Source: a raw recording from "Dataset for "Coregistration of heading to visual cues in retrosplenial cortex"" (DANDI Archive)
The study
The authors image calcium activity in the retrosplenial cortex of awake, head-fixed mice inside a round, air-floated chamber with visual cues on its wall, and ask how this cortex relates the sense of heading to visual landmarks. Other recordings have the mouse move the chamber, turn the mouse itself, or image incoming axons.

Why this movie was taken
It is one of many recordings, not chosen for what it shows. A motor turns wall and floor around female mouse SKKS125 (first rotation block, lit according to the protocol). Excitatory neurons express GCaMP6s (Slc17a7-Cre; brighter when calcium rises). Single two-photon fluorescence panel, 1.36 µm per pixel, about 650 µm across. 150 frames, 0.4 s apart, 0 to 59.6 s (assuming 10 raw frames/s as in the paper; the file states about 20). Heading starts at 232° and advances about 21° per second; full turns end at 17.2, 34.4 and 51.1 s. Cue positions are not recorded. Four raw frames are averaged per frame, so brief events are blurred. Sideways motion is corrected by rigid shifts, which may leave streaked edge strips; focus shifts remain. Bleaching is uncorrected; contrast is fixed; the picture may be rotated or mirrored.

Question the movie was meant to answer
Does the activity of individual neurons vary with heading as the chamber turns, and how does it compare from one turn to the next?

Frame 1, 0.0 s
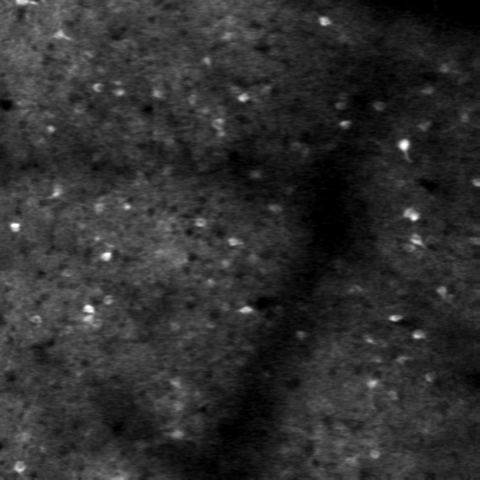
Excitatory neurons of the mouse retrosplenial cortex fill this field, embedded in a neuropil of labelled dendrites and axons. This cortex receives visual input and head-direction signals from the thalamus, and is thought to tie landmarks to the sense of heading. When a neuron fires, calcium enters and GCaMP6s brightens, then fades over a second or more, so at 21° per second even a brief burst would smear across tens of degrees. Because the head is fixed while wall and floor turn, the vestibular organs should report no rotation; visual cues, and perhaps the floor moving underfoot, must supply any heading signal. Three full turns will test whether the same cells respond at the same headings.

At 232°, a few dozen somata stand out from the neuropil. Several are dim rings, because the indicator stays out of the nucleus, as expected of healthy cells. A minority are much brighter, one with a process leaving its soma; they may be active, or may simply hold more indicator, which one frame cannot settle. The broad dark band is probably the shadow of a blood vessel above the imaging plane, and the small dark spots are probably unlabelled or quiet somata and vessels cut across.

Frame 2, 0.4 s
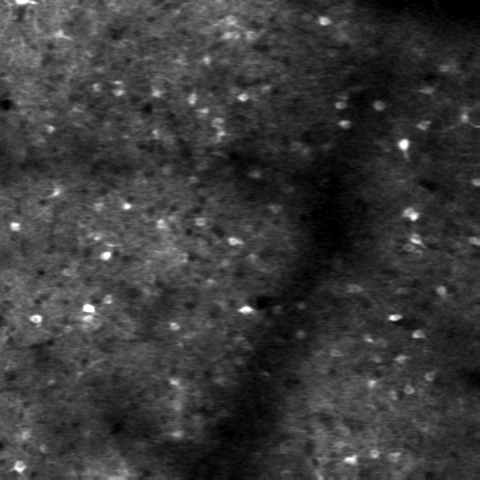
A scattered subset of neurons fires as the heading moves about 8° to roughly 240°, and the neuropil brightens with them. Labelled dendrites and axons across the field gain roughly 16–21% within 0.4 s, about fifty somata rise clearly and only a few dim. The tissue texture matches the first frame as closely as in any quiet pair of frames, so a change of focus is a poor explanation. The strongest case for calcium entry is a soma left of the brightest pair: it was a dim ring and now has a much brighter rim around a nucleus still visible in the same place, as expected if GCaMP6s brightened without the cell leaving the plane. The responding somata are too dispersed to suggest one local cluster.

Several fine processes also light up, including branches from a soma near the field's edge. Some of the even rise could come from the start of recording, but the brightest soma barely changes, so it is not simply more light on everything. Shared recruitment by motion onset or arousal is likely, and heading tuning cannot be inferred from one episode. Most of the brightest cells stay bright, which still does not separate sustained activity from high indicator content.

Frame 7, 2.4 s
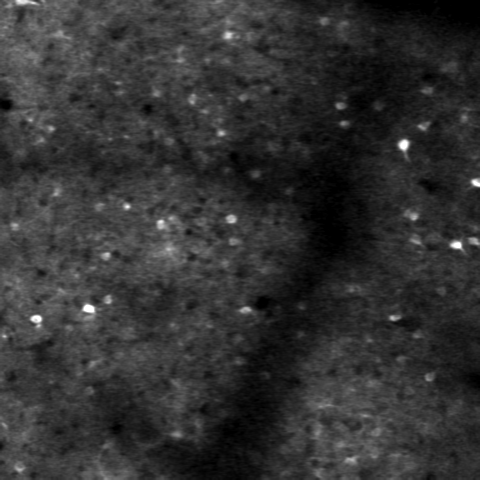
The population has changed membership: the neurons recruited early are falling quiet while a few others begin firing, as heading moves from about 240° to 282°. Many somata that stood out at 0.4 s fade in place over about two seconds, the pace expected of GCaMP6s after a burst. This supports a shared, brief activation at the start, perhaps from motion onset or arousal, though slow refocusing could still contribute. The branched soma near the field's edge and its processes fade too.

Against this decline, two somata in the group beyond the vessel shadow light up from about 1.6 s (265°), one with a short process. Across the shadow, another soma appears by 2.0 s (274°) as its neighbour dims. Opposite changes so close together are hard to blame on focus alone, so these cells probably fired. They are candidates for heading tuning, and the test is whether they return near these headings next turn, around 18.8 to 19.6 s.

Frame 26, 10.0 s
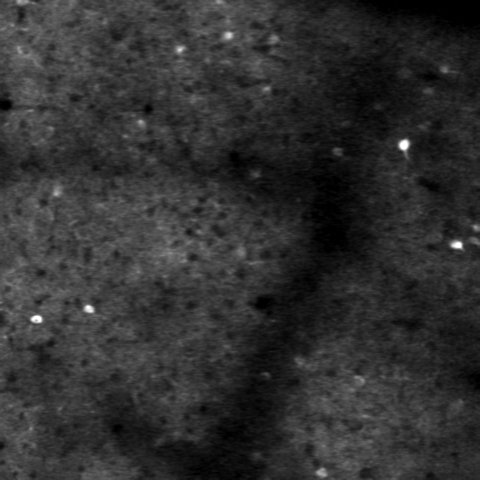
The early active group falls quiet, and a few scattered neurons then fire one after another as heading moves from 282° through 0° to about 81°. Most of the central somata fade in place by 4.8 s (332°), leaving a field where many cells are no brighter than the neuropil. The dark vessel profiles and the brightest somata hold their positions and sharpness, so falling calcium explains this better than a lost focal plane and supports a shared activation at the start. The fine texture of the tissue does change slowly, however, so a gradual drift in depth may add to it.

One soma at the left brightens by 4.8 s, stays bright to 8.8 s (56°) and is fading at 10.0 s. That outlasts a single GCaMP6s decay, so it probably kept firing. Others are briefer: one flares at 6.4 s (6°), and one with branching processes at 7.6 s (31°). Such staggered activity is what heading tuning would produce, but also spontaneous firing. One soma near the top is bright around 3.6–4.8 s and again at 8.8–10.0 s, so a single narrow preferred heading fits it poorly.

Four very bright cells persist across some 160°, too wide for sharp tuning. Two of them were dim when the movie began, one switching on at 0.4 s and one of the 265° candidates at 1.6–2.0 s, so prolonged firing fits those two better than high indicator.

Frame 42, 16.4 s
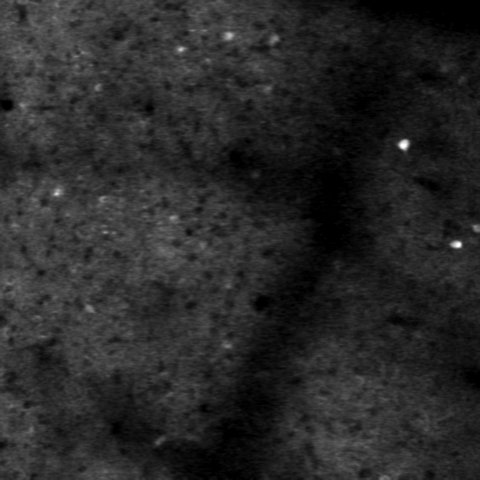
Neurons keep firing in staggered order as heading moves from 81° to 215°, close to one full turn, while the brightest pair at the left loses its signal. One of the pair fades from 11.2 s (106°); its neighbour dims more slowly, then nearly vanishes between 13.2 and 14.4 s. Falling calcium fits the gradual part, so high indicator alone is a poor account of these two. Both partly reappear at 15.2 s, however, and the tissue texture shifts briefly around 14.0–14.8 s, so a change of depth probably contributes to the sharp drop. The two brightest cells beyond the vessel shadow persist.

Clearer activations arise elsewhere. A soma near the lower edge lights up at 12.0 s (123°) and another beside the shadow appears at 15.2 s (190°). In the top group, the soma with branching processes that fired weakly at 31° fires again, more strongly, from 13.2 s to a peak near 14.4 s (148–173°), so this cell does not prefer a single heading. The left soma rebrightens around 12.0–14.4 s, which argues against a single narrow preferred heading for it too. Whether this order repeats will separate tuning from spontaneous firing.

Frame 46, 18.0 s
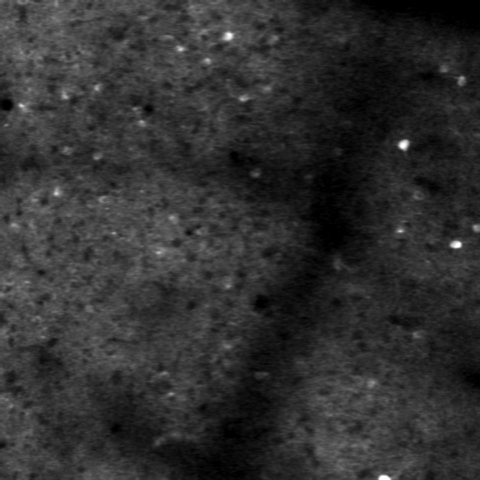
Many scattered neurons become active together as the first turn closes and the second begins, with heading moving from 215° through 232° to about 249°. Recruitment is gradual at first: a soma cut by the lower edge of the field climbs from a dim ring to very bright by 17.6 s (240°), while one beyond the vessel shadow and a pair farther up on that side strengthen from 16.8 s. Then, between 17.6 and 18.0 s, several more cells appear at once on the opposite side, some as rings around dark nuclei.

The graded rises fit GCaMP6s reporting repeated spiking. The vessel profiles, tissue texture and persistent bright cells hold steady through the last, abrupt step, and a soma in the top group fades meanwhile, so a focus shift is unlikely to explain it.

A dispersed activation also came near 240° on the first turn, but almost none of those neurons take part now. A cue seen at this heading should call up the same cells, so shared tuning is a poor account of the two episodes, and arousal drawing on different neurons is more likely. Slow drift in depth since the start may have carried some of the first group out of the plane.

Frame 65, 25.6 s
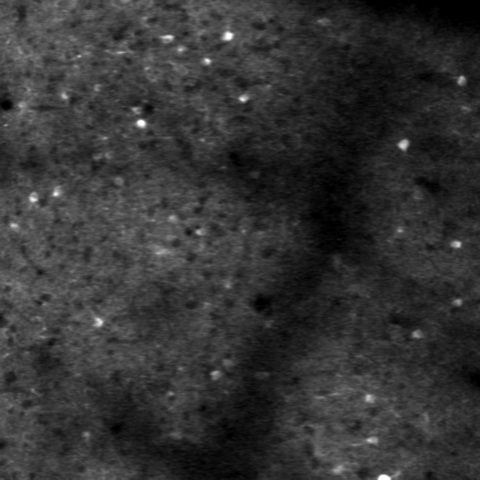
The retrosplenial neurons continue their staggered firing as the second turn carries heading from 249° through 0° to about 51°. A soma in the top group peaks around 19.2–20.4 s (276–301°), then dims slowly. A soma beside a dark vessel profile brightens by 20.4 s and stays bright, suggesting repeated spiking, whereas a fainter ring-shaped soma shows only from 18.8 to about 20.4 s, closer to one brief burst.

By 25.6 s another scattered set has appeared, including one of two adjacent somata at the left, a soma with short processes, and several cells beyond the vessel shadow. Fine processes emerge too, so a slight focus change may contribute. Such dispersed recruitment at 51° weakens the idea that it belongs to 240°, and the lower-edge soma remains bright across roughly 160° after its rise.

The two candidates from 265° fail their test in opposite ways. One had faded within a few seconds last turn and stays dark at 276°. The other has never switched off: it has been bright through a full turn, and dims only slowly after about 20 s, which suggests prolonged firing rather than a preferred heading. The soma with branching processes that fired at 31° last turn also stays dim as that heading passes; the one lit at 25.6 s lies elsewhere.

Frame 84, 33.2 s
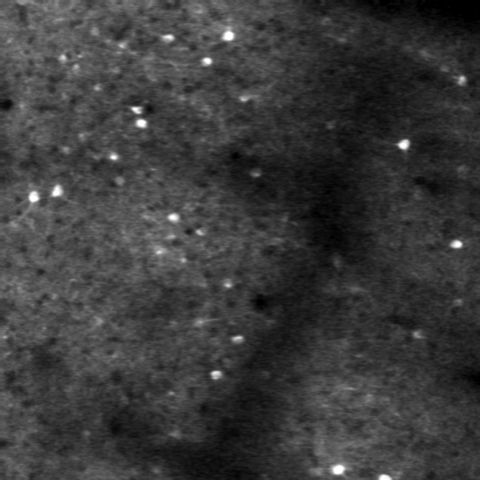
Scattered retrosplenial neurons take over from one another as heading moves from 51° to 209°, but with very different time courses. The soma with processes dims within one or two seconds of 25.6 s, as expected after a short burst. One near the upper left lights up by 28.0 s (104°) and fades by 32.0 s, and another in that region appears by 30.8 s (161°) and dims slowly.

Others build up calcium, probably through repeated spiking. The adjacent pair at the left dips at 28.0 s, then brightens by 30.8–32.0 s and holds, with a process now visible on one. One of the two was dark throughout the first turn, including at these headings, and the other has fired at several headings, so neither shows a stable preference, although slow drift in depth could have hidden the first. A soma beyond the shadow near the lower edge strengthens from 79° and stays bright from about 137°; it lies far from the one that fired at 123° last turn, which stays dim now. Its neighbour cut by the edge has stayed bright through nearly a full turn, so narrow tuning fits it poorly.

At the end, an elongated central soma that had been dim for two turns brightens sharply by 33.2 s with its surroundings unchanged, so it probably begins to fire.

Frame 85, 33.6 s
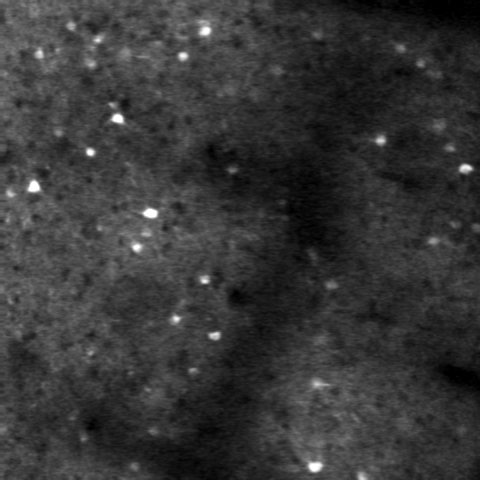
The brain tissue probably moved under the microscope here, so most of the change is not a firing pattern. As heading advances only from 209° to 218°, nearly all somata and the dark vessel profiles keep their spacing but jump together by about 33 µm, carrying a bright cell in from beyond the field's edge. The mouse probably made an abrupt movement, though failed motion correction could account for much of the sideways jump.

Depth changed too, since the fine tissue texture no longer matches even when the sideways shift is undone. One member of the left pair dims sharply and its process disappears, while its neighbour stays bright and looks more triangular. Another persistent soma also changes from round to triangular, with short processes at its base, as a new slice through a pyramidal neuron would look. Persistent cells beyond the vessel shadow dim as other somata brighten or appear. Some of these may have fired, but that cannot be separated from refocusing. The elongated central soma is the best exception, because it was already brightening before the jump.

Because the spacing is kept, cells can still be followed across the jump by one constant offset. Their brightness cannot be compared fairly across it, which compromises the coming comparison near 240°.

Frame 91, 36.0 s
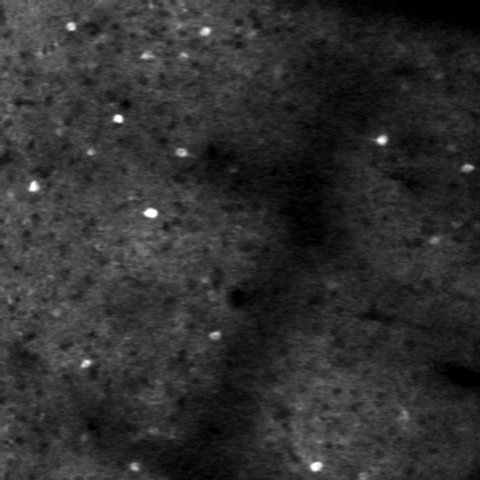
The retrosplenial population becomes sparser as the second turn closes and the third begins, with heading moving from 215° through 232° to about 265°. Tissue position holds after the jump. Several central somata, including the one below the brightest elongated cell, fade over one to two seconds, as expected if GCaMP6s is reporting calcium clearance after firing, perhaps after activity linked to the movement. A few cells rise meanwhile: a soma in the upper left flares at 34.4 s (232°) then dims, while a ring-shaped soma beside a vessel and another at the lower left emerge by 34.8 s (240°) and stand out at 35.6 s.

The whole field blurs at 35.2 s and resharpens, so the tissue probably moved briefly again; abrupt gains afterwards, including a soma with a short process beyond the vessel shadow, may be partly refocusing.

No broad recruitment returns near 240°. This weakens a heading-locked explanation for the earlier group activations without excluding it, because the sampled plane may have changed.

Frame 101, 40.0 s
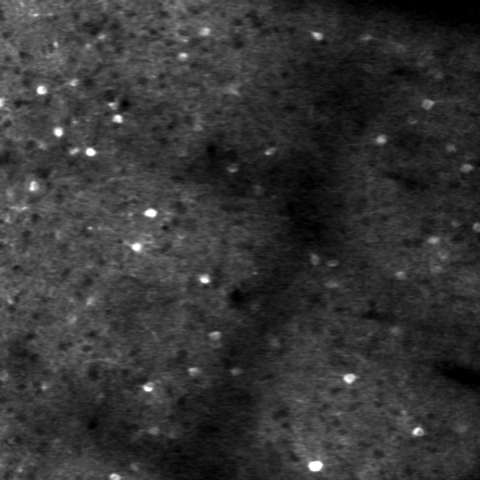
Many scattered retrosplenial neurons become active together again as heading moves from 269° to 355°, while the cells that stood out just before fall quiet. The soma below the brightest elongated cell, which seems to be the one that had faded, starts rising by 36.8 s (286°) and keeps climbing. Two dim somata in the upper left then brighten sharply in place between 37.2 and 38.0 s (295–312°), and another there builds up until 40.0 s. A central soma and two beyond the vessel shadow follow. Meanwhile the ring-shaped soma beside the vessel and the one at the lower left fade.

Vessel profiles stay in place, the fine tissue texture changes little from about 37 s, and several cells were already faintly visible, so GCaMP6s is probably reporting repeated spiking. Slow settling in depth just after the movement could add to the earliest rises, since fine processes emerge too.

On the first turn the visible population was quietening through these headings. This contrast favours arousal or movement-related activity over a common heading response, although individual cells may still be tuned.

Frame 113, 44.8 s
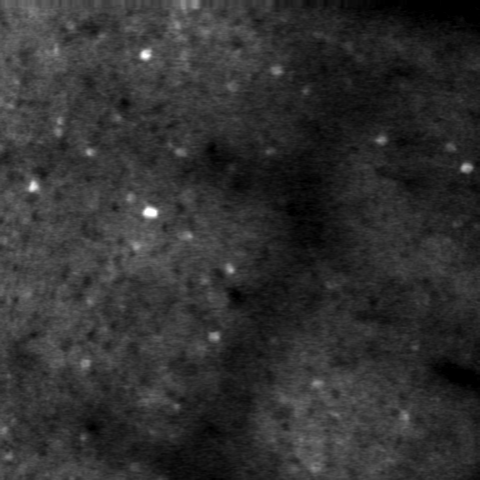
The imaged plane probably slid abruptly to a different depth as the heading moved from 355° to 98°, so most of the apparent silencing is not a firing pattern. At 42.8 s (56°) many somata dim together while the small dark profiles and fine neuropil texture blur. The brightest soma beyond the vessel shadow, steady until 42.4 s, loses most of its signal in one frame, too abruptly for GCaMP6s decay. One soma at the left again turns triangular, as a new slice through a pyramidal neuron would look, and previously unseen somata appear. Their disappearance gives no evidence about heading preference.

Calcium activity is clearer before the plane changed. A central soma near the vessel junction brightens by 40.8 s (12°), and a lower central soma, until then moderate, flares at 41.6–42.0 s (29–38°). One in the top group peaks by 41.6 s as well; it is the cell that switched on at 276–301° last turn, so its firing does not return at one heading. All rise in place with sharp surroundings. The brightest elongated cell stays bright throughout, so it probably spans both depths or keeps firing.

The cells that rose before 40.0 s are now lost together, as expected if they share a plane that has gone out of focus. It says little about why they rose.

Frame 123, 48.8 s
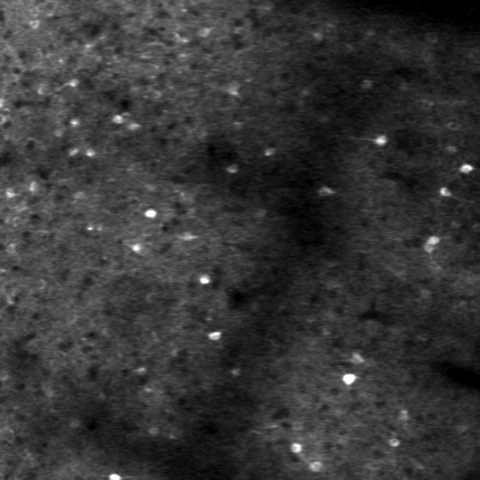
The imaged plane drifts back toward its earlier depth as heading moves from 98° to 184°, and a scattered group of neurons then becomes active. Fine tissue texture sharpens by 45.6 s and largely matches its earlier state by 46.8 s; meanwhile the bright soma near the top flattens and is lost, and the triangular left soma shrinks and dims. The elongated cell stays bright throughout.

Between 46.8 and 47.6 s (141–158°) many somata and fine processes appear together and the neuropil brightens, although the texture no longer changes, so shared firing is now more likely than cells re-entering view. One of them, beyond the vessel shadow, becomes very bright; it had vanished when the plane slid, which supports a reversible depth change. The soma that dominated that side before the slide recovers only partly, from about 48.4 s. In the upper left, a soma beside a dark vessel profile brightens by 48.0 s; beyond the shadow, a cell near the field's edge and an adjacent pair strengthen by 48.8 s, with processes emerging. Slight refocusing could still contribute.

The comparison on this turn is largely unusable from about 56° to 141°. The recruitment came at headings unlike those of the earlier group episodes, which again favours arousal or movement over a common heading response.

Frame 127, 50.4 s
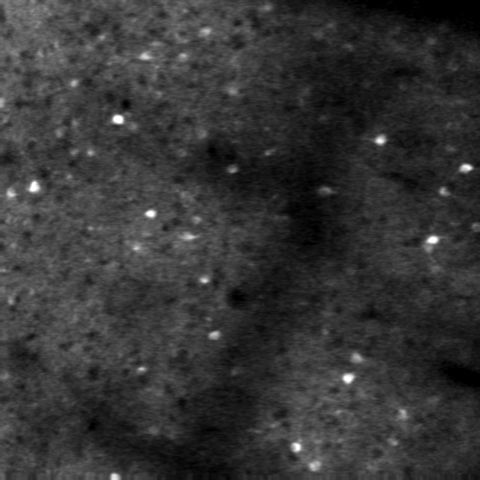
A few retrosplenial neurons raise their calcium one after another as heading moves from 184° to 218°, while many others dim, probably from a mix of GCaMP6s decay and renewed depth drift. The clearest activation is the upper-left soma beside the dark vessel profile: it brightens further by 49.2 s (192°), while its immediate neighbours barely change, then stays bright as they fade, suggesting sustained spiking. Its place beside that vessel identifies it as the cell that switched on near 301° last turn and stayed lit for most of a turn, so this heading is not its preference. Beyond the vessel shadow, one of two touching somata brightens by 50.4 s (218°) while its partner dims, which also favours firing; it is the cell that was bright through the whole first turn.

The left soma's rise from 50.0 s is less secure, because its triangular outline returns, as it did when the plane shifted before. Several upper-left somata fade gradually and fine processes blur, including the one leaving a bright soma beyond the shadow. Both fit slow refocusing, so this dimming cannot be read simply as silencing.

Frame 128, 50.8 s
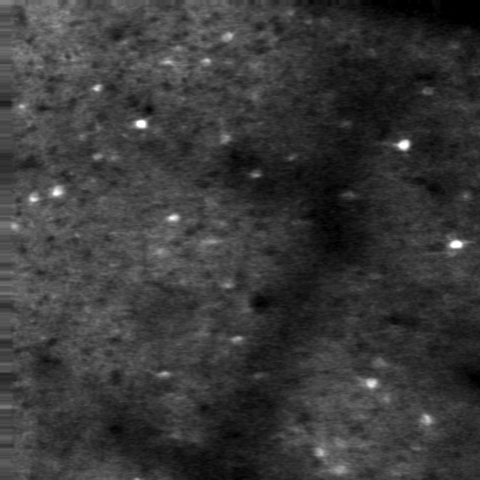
The picture steps back into its original register just before the third turn closes, so this is not a new firing pattern. As heading moves from 218° to 227°, somata and dark vessel profiles move together by about 32 µm while keeping their spacing, which undoes the jump of 33.6 s. A streaked strip appears for the first time along one side, meaning that the correction has now shifted the picture past the recorded area. The tissue was therefore probably still displaced, and motion correction caught up with it.

Depth changed little in a lasting way, because the tissue texture before and after still matches once the step is undone, unlike at 33.6 s. Many central and lower cells blur or dim and the triangular left soma looks rounder, as a brief movement within this frame would cause. These gains and losses cannot be read as firing or silencing, though the upper-left soma beside the vessel and the brighter of the two touching somata stay bright.

The two steps are almost exactly one turn apart, but they run in opposite directions, so they do not look like one movement repeated at a heading, and turn one had none. The spacing is more likely coincidence. Real movement locked to heading could still mimic tuning, but this step is weak evidence for it.

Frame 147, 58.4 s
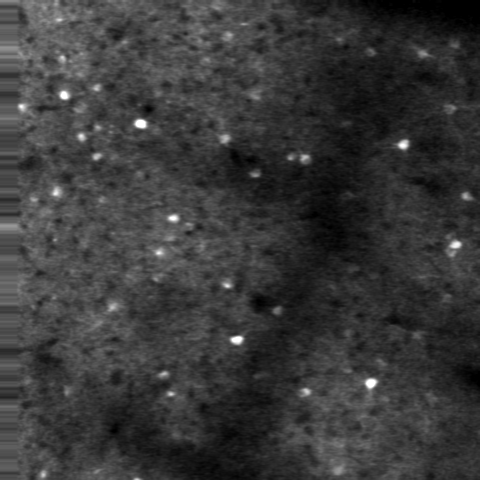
Retrosplenial neurons come into view together again early in the fourth turn, as heading moves from 227° to about 26°. The field holds its position and its texture sharpens by 51.2–52.0 s, then settles until about 54 s, so refocusing contributes. The largest step falls between 53.2 and 54.4 s (277–303°): one upper-left soma becomes very bright and stays so, suggesting sustained spiking, while two deep in the field beyond the shadow fade.

About half of the neurons recruited in the third-turn episode at 37–40 s take part again, more than chance would give. The soma below the elongated cell returns near 277–303°, having risen from 286° last turn, but it was also bright at 158–209° on both preceding turns. The very bright upper-left soma rose at 312° last turn and at 277–286° now. Of the two that had brightened sharply beside it at 295–312°, neither does so at those headings now. Turn one was quietening here. A shared set of cells called up by arousal therefore rivals heading tuning.

The cleanest firing is late: a lower central soma, moderate throughout, brightens strongly in place between 57.2 and 58.4 s (1–26°) while surrounding structures barely change. It also flared at 29–38° last turn, before the plane slid, but was dark there on turn two, so it is only a candidate for heading preference. A different central soma that fired near 12° last turn gives no clear peak now.

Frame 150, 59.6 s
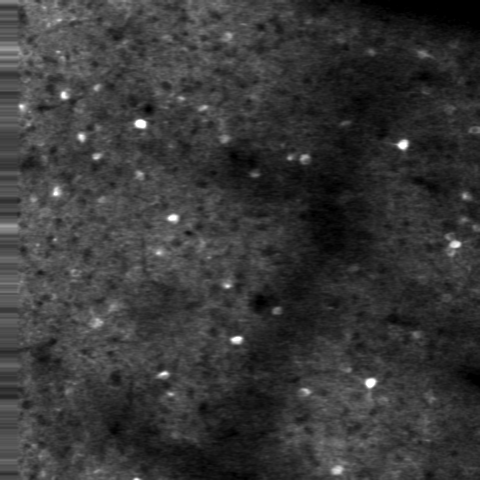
A few retrosplenial neurons exchange activity as heading moves from 26° to about 51°, though slight refocusing contributes. The most credible calcium rises are gradual: a ring-like soma in the upper left strengthens from 58.4 s, and one in the lower left brightens from 58.8 s. The upper-left cell had fired at 295–312° last turn and stayed quiet there this turn, so its firing did not follow heading. A soma at the lower edge brightens by 59.6 s. Meanwhile the soma beside the upper central vessel profile fades, as GCaMP6s would after firing. However, a process becomes visible above it, another bright soma changes outline and the tissue texture sharpens, so depth probably shifted slightly. Two small somata that appear only at 59.6 s are therefore less secure.

The movie ends with individual neurons clearly varying in time, but none convincingly repeating at one heading. The strongest cells span wide angles, and the population one turn apart is barely correlated (about 0.02); tuned responses added to a fifth of the cells would have raised that to about 0.18. Widespread strong tuning is therefore unlikely in this stretch, but a few tuned cells cannot be excluded, because depth changed and one sector of the third turn was lost. Stable tissue and more turns would be needed.

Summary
Excitatory retrosplenial neurons use landmark and head-direction inputs known from other work. In this head-fixed mouse, the turning chamber should supply visual and perhaps foot cues without vestibular rotation signals. GCaMP6s reports spiking as calcium rises that outlast it.

A scattered group, with the surrounding neuropil, brightened at 0.4 s and faded by about 4.8 s; sparser, staggered activity followed, leaving few bright cells at 16.4 s. Other groups appeared around 17–18, 37–40 and 47–48 s, and again from 52 s, when refocusing contributed. Some cells flared for about a second, while others stayed bright for many seconds.

The field shifted about 33 µm at 33.6 s, with a real change of depth, and stepped back into register at 50.8 s. The streaked edge that begins at 50.8 s and widens suggests that the tissue was still displaced then and correction had caught up. Depth also drifted slowly over the first turn and slid abruptly at 42.8 s, largely returning by 46.8 s. Cells can be matched throughout by one constant sideways offset.

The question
Partly. Individual activity varies as the chamber turns, but it does not repeat from turn to turn in any way seen here. One turn apart, the population is barely correlated (about 0.02), whereas tuned responses added to a fifth of the cells would give about 0.18. Candidates fail individually: of two somata that lit at 265°, one stayed dark next turn and the other stayed bright for a full turn. A top-group soma fired at 276–301° on turn two and near 29° on turn three. Another is near its brightest from 18 to 34 s, so being bright at 16.4 and 33.6 s (both about 218°) means little. The elongated central cell is dim until 33 s and bright from then on, which fits sharp tuning poorly. A lower central soma fired near 29–38° and 1–26° on the last two turns, but not on turn two, and is the best remaining candidate. Depth changes, especially at 42.8–46.8 s, mean a few tuned cells cannot be excluded.

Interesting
1. Dispersed neurons were recruited in episodes at different headings. The first two, both near 240°, shared almost no cells, whereas those at 37–40 and from 53 s shared about half. Arousal or locomotion could drive them. Confidence that they are calcium rather than focus is moderate for the first four and low for the last. Pupil and paw tracking, with a second indicator for movement, could test this.

2. Some neurons stayed bright for tens of seconds while others flared briefly. Several of the persistent cells, including the elongated one, switched on during the movie, so prolonged firing is more likely than permanently excessive indicator. Some reach the top of the display, hiding further changes. Structural labelling and cell-attached recording would help.

3. One bright soma beyond the vessel shadow shows a process leaving in one direction at 0.0 s and in another from 33.2 s, clearest at 48.8 and 59.6 s. Different neurites probably entered the plane as its depth drifted, perhaps through posture or brain movement. Confidence is moderate. A reference z-stack and body video could test this, and whether such movement recurs at particular headings; another motor-turned recording of this mouse showed no comparable field shift.

